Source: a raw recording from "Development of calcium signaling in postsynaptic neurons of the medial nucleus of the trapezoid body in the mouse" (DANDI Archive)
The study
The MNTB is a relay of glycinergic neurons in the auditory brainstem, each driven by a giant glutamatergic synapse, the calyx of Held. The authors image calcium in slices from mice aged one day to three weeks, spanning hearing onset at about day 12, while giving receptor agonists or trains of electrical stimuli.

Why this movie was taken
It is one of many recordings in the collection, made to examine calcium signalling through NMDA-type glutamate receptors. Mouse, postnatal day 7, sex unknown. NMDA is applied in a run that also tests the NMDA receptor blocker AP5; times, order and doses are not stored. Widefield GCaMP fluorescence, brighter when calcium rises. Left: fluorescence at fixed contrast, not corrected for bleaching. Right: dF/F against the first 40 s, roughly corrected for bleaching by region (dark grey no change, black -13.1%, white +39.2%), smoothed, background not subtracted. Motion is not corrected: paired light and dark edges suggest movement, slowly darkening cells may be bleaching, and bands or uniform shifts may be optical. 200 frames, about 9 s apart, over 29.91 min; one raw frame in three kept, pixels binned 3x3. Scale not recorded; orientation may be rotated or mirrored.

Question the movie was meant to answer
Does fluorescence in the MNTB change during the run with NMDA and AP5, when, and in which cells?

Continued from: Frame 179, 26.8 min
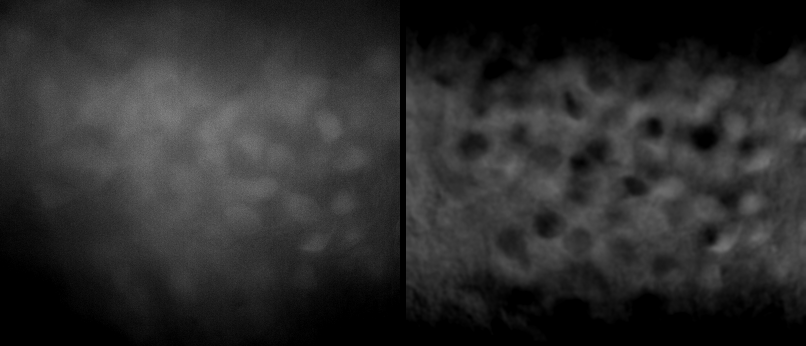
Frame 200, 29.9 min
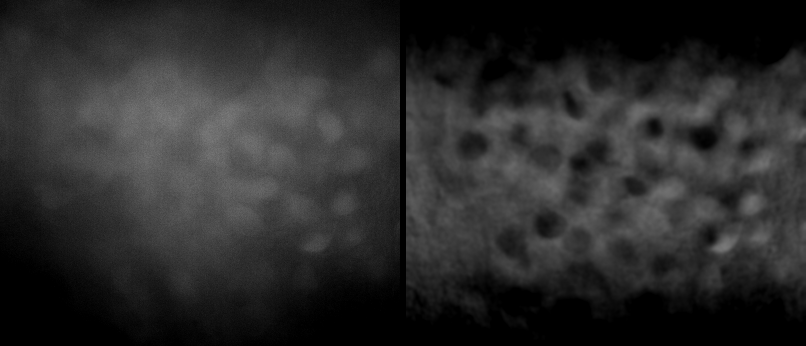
The MNTB neurons end the run without a third calcium rise. No soma fills in as a bright disc, and the central dark discs hold their contrast. The marginal band keeps flickering; when it lifts, as at 27.4 and 28.9 min, it uncovers dark somata as before, so it hid no sustained response at those times. Near the side margin, the small lower soma stays slightly brighter than its surroundings. The lowest bright profile looks fuller, thinner, then fuller again. Reversible focus wobble explains that better than calcium in one cell, so the residual brightness is weak evidence for continued NMDA-receptor entry.

Over the whole run, the cells showed one large rise that began near 2.6 min, peaked near 3.6 min at about 29% and took some ten minutes to decay, then a widespread rise about a quarter as large from about 16.6 min, which peaked near 18 min and was nearly gone by 22 min. A smaller second response would fit AP5 block, but desensitisation, a weaker dose and bleaching could also reduce it. Without drug times, receptor identity remains unproven.

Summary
MNTB neurons normally receive glutamate from the calyx of Held. Bath NMDA needs no calyceal release: open NMDA receptors admit calcium, depolarisation probably recruits voltage-gated channels, and pumps, exchangers and mitochondria restore the balance. The neurons began at a steady baseline. A few mostly sharper somata stood out first, at about 2.6-2.7 min. Deeper cells and the tissue between them followed, and the middle of the nucleus peaked about 29% above baseline near 3.6 min. Central cells then faded while some lower cells lagged. Recovery had a fast part and a long tail: half the peak was lost by about 5.7 min, but some 10% remained at 7.5 min and about 5% at 11.6 min.

After a quiet phase, a second rise about a quarter as large began at about 16.6 min, nearly everywhere at once, and strongest in a few somata near the side margin. It was level by about 18 min, faded from 18.5 to about 22 min, and no third rise followed. The marginal bands were optical. The lasting dark discs lie where sharp somata sat at 0.0 min, so they mainly record focus shift or movement, with some bleaching, rather than calcium below rest.

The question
Partly answered. MNTB fluorescence does change, twice. From 2.6 to 3.6 min many somata brighten as filled discs on top of a strong rise in the surrounding tissue, then recover over about ten minutes. From about 16.6 to 18.5 min nearly the whole field rises by about 7%, with a few side somata gaining about 9%. That second event is real in the signal, but less of it can be assigned to single cells, and an optical share cannot be excluded. Apparent non-responders cannot be trusted, since many had left focus. The last few per cent of recovery, after about 12 min, cannot be separated from bleaching.

The movie does not show that NMDA caused either rise or that AP5 blocked anything. A first rise near 3 min also appears in another such run from the same animal and in two NMDA-only runs at this age, which makes an early NMDA exposure likely. The same animal's other run shows no comparable second rise. A smaller second response fits incomplete AP5 block, but also desensitisation, a weaker exposure or bleaching.

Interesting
1. The slice moved as it responded. It was already drifting, but its speed roughly tripled between 3.2 and 4.1 min, around the calcium peak, reaching about a third of a soma width, and it moved again, more gently, during the second rise. A similar surge followed the response in the other run from this animal. NMDA-driven swelling might push the tissue (swelling is the usual account of activity-linked optical changes in slices, PMC3585794), but solution exchange could too. The movement is well supported; its cause is a guess. Track calcium-insensitive red fluorescence in z-stacks, with vehicle and AP5 controls.

2. Neurons rose and recovered out of step. The first responders were mostly sharp at rest, blurred somata followed about half a minute later, and some lower cells peaked last. Diffusion from the slice surface would give this order, but receptor number, calcium buffering or maturity could differ as well. The order is moderately certain. Perfuse a dye to map drug arrival, reverse the flow direction, then compare NMDA currents and calcium decay in early and late cells.

3. The second rise was small and widespread, and present in one of two such runs from this animal. This could mean NMDA breaking through a competitive block, receptors still desensitised, or AP5 washing out with NMDA present. Confidence in the event is good, in its cause low. Repeat timed NMDA pulses at several doses with and without AP5 under focus-corrected two-photon imaging; a competitive block should yield to more NMDA, desensitisation should not.

